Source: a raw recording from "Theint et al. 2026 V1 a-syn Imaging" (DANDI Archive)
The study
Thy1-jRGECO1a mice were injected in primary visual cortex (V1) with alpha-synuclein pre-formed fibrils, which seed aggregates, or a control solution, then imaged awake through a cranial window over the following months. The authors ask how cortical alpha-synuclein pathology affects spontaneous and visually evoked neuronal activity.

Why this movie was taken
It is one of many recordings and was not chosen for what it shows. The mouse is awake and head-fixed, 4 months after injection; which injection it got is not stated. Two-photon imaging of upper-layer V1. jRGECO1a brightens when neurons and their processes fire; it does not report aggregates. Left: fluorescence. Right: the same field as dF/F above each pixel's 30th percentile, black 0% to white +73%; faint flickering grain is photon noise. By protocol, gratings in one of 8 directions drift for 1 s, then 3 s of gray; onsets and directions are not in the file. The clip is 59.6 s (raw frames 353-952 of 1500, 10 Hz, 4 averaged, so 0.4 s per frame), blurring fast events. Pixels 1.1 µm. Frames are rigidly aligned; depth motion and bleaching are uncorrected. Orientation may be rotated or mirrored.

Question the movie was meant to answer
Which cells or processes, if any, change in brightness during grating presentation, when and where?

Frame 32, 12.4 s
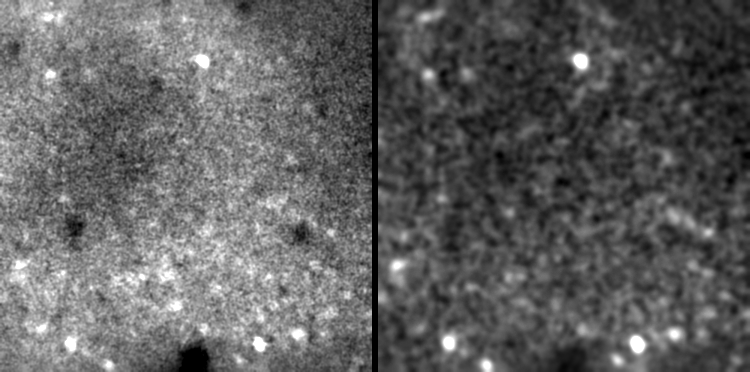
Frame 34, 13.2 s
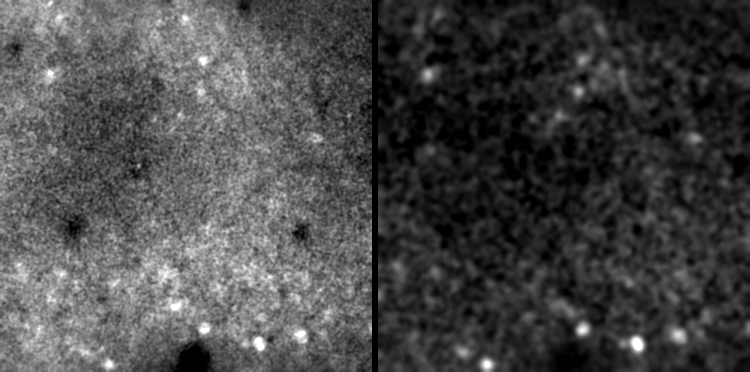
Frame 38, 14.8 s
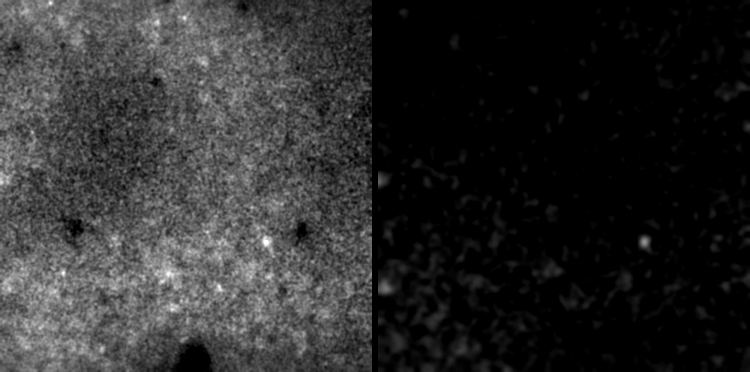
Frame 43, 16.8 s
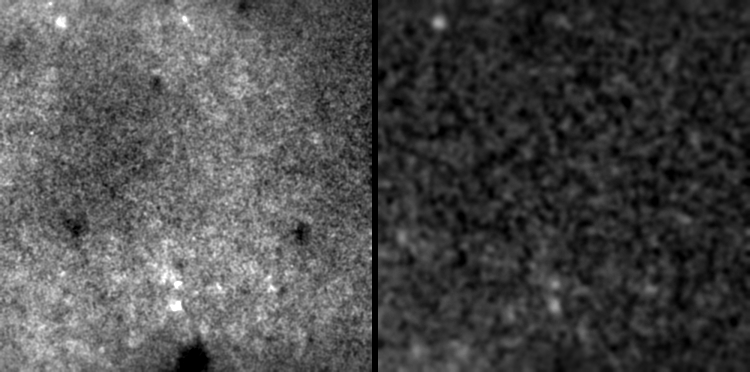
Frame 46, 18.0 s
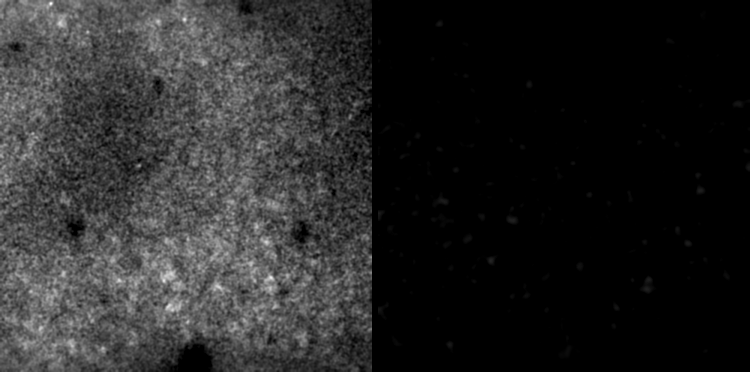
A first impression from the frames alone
One cell or thick dendrite fires between the shared lifts rather than within them. The same site is bright at 10.0, 11.6, 32.0 and 35.6 s. The notes describe these as separate events. The close-ups place all four at one position, while it is not conspicuous at the strong lifts at 8.8, 12.4, 24.8 or 45.2 s. At 32.0 s it is among the strongest signals while the surrounding neuropil is near its floor. Inference: the cell may be suppressed by the preferred input of its neighbours, may respond to stimulus offset or gray, or may follow internal state. Four events are few, and random firing could fall between lifts by chance.

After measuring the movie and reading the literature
One sparsely firing cell, not locked to gratings
A single cell-sized spot in mouse visual cortex really flashes at the four times the first reader named, but it also flashes at least two or three more times, and with 1 of 7 flashes falling in the grating-locked rises its timing cannot be told from chance in this one minute.

The site is real, but the test needed for the claim, a phase histogram over the whole recording with stimulus directions and behaviour, could not be run. What follows uses 600 of 1500 raw frames.

Beside the large vessel, a compact profile 8-11 displayed pixels wide brightens at 10.0, 11.6, 32.0 and 35.6 s, 4 of 4 named events, with fitted centres within about three pixels. Residual shifts are at most 0.5 px and do not follow its trace; depth motion is less well excluded. It is quiet at all four strong lifts the reader listed. Two neighbours fire at 11.6 and 32.4 s but are separable.

Three further events, at 30.8, 42.8 and 56.4 s, were missed; the total is 6-8 depending on settings. The field brightens every 4.00 s, in the same bin in 12 of 15 cycles, matching the 1 s grating plus 3 s gray protocol; this rhythm is absent in the spontaneous movie. That the lifts are grating responses is inferred from that match. One of 7 events falls in the lift bins where 2.1 are expected (p = 0.40); for the named four it is 0 of 4 (p = 0.30). By brightness, 2 of 7 lie in the brightest fifth of frames and 3 of 7 in the dim half. Phases are not significantly clustered (p about 0.26) and the correlation with the field is 0.06.

Against my reading: 6 of 7 events do lie outside lifts, activity in lifts is third lowest of ten alignments, and no site in this movie, 0 of 5, is significantly locked, although the measure finds locked sites elsewhere. Lift-time events would have been seen, since 45 of 45 injected spots were detected. But with seven events only tight locking would be found reliably (96%); loose gray preference would be found 19-28% of the time. So tight offset locking is disfavoured, loose preference is unresolved, and the claim of out-of-phase firing is unsupported rather than refuted.

The best account is one sparse, bursty neuron weakly tied to the stimulus-driven population. Cell type, cause and mechanism are untested. Such cells are ordinary: many V1 neurons do not join grating ensembles and others are inactivated, about half of superficial layer 2/3 cells do not respond to gratings, and pyramidal cells include soloists. Nothing is left as new. The cell was not seen firing repeatedly in 2 of 2 same-mouse movies, where identity is unassured. Treatment is unknown, so nothing bears on alpha-synuclein; the source paper could not be opened.

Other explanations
(1) Loosely gray-preferring, suppressed or offset cell, about 18%. For: 6 of 7 outside lift bins, mean phase 3.4 s. Against: p 0.40, phases spread from 2.0 to 0.4 s, no negative correlation. Tight offset timing (0.4 s jitter) is disfavoured; loose preference is untested in effect (power 19-28%). (2) Running/arousal-driven firing, about 12% as the specific cause. For: clusters at 10-11.6 s and 30.8-35.6 s. Untestable: no behaviour. (3) Two cells merged, about 3%. For: neighbours 12-13 px away at 11.6 and 32.4 s. Against: centres within about 3 px in every fitted event. (4) Motion, depth or noise, about 2%. For: frame 81 is at the 1st percentile of similarity to the mean image, and rigid alignment leaves depth motion. Against: shifts at most 0.5 px, compact multi-frame events, z to 9, other sites unaffected. (5) Direction-tuned cell answering few of 15 trials: cannot be judged without directions. (6) Alpha-synuclein effect: treatment unknown, cannot be judged.

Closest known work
Nearest: PMC11015011 (opened, passages): awake mouse V1 L2/3 under drifting gratings has coactive, inactivated (offsemble) and non-participating neurons, the last the largest group (291 of about 538 per ensemble). Same: cells outside the stimulus-driven group are ordinary, and inactivated ones are known. Differs: many known trials. Also opened: PMC6557841, pyramidal cells range from network-coupled to soloist; PMC7092962, only about 50% of superficial L2/3 cells respond to gratings; PMC5519560, neuropil responses more reliable than somatic; PMC4537103, late reactivation after a grating flash; PMC6181368, Thy1-jRGECO1a half-decay 110-180 ms, so 0.4-1.2 s events imply repeated firing (inference). Nothing is left as new.

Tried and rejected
A phase-randomised surrogate for the 4-s fold gave p = 0 everywhere including the spontaneous movie; invalid, since it preserves power at that period; replaced by the periodogram and spontaneous contrast. Correlation map: scattered peaks to 0.41, no traced dendrite (that script failed before its motion test, redone). Alternative ROIs, annuli, thresholds, lift windows and onset rather than peak times did not change the conclusion (lift-window p 0.3-0.6). Could processing have produced it? 4-frame averaging blurs timing by 0.4 s and can merge events; the per-pixel 30th percentile affects dF/F size; the 60 s excerpt limits power; none plausibly creates a compact, repeated source, and events were measured in the left panel (de-gamma'd, 8-bit). Annulus subtraction could over-subtract during lifts; 45/45 injections were still found. The four-event impression itself came from a display that omitted or underplayed three events.

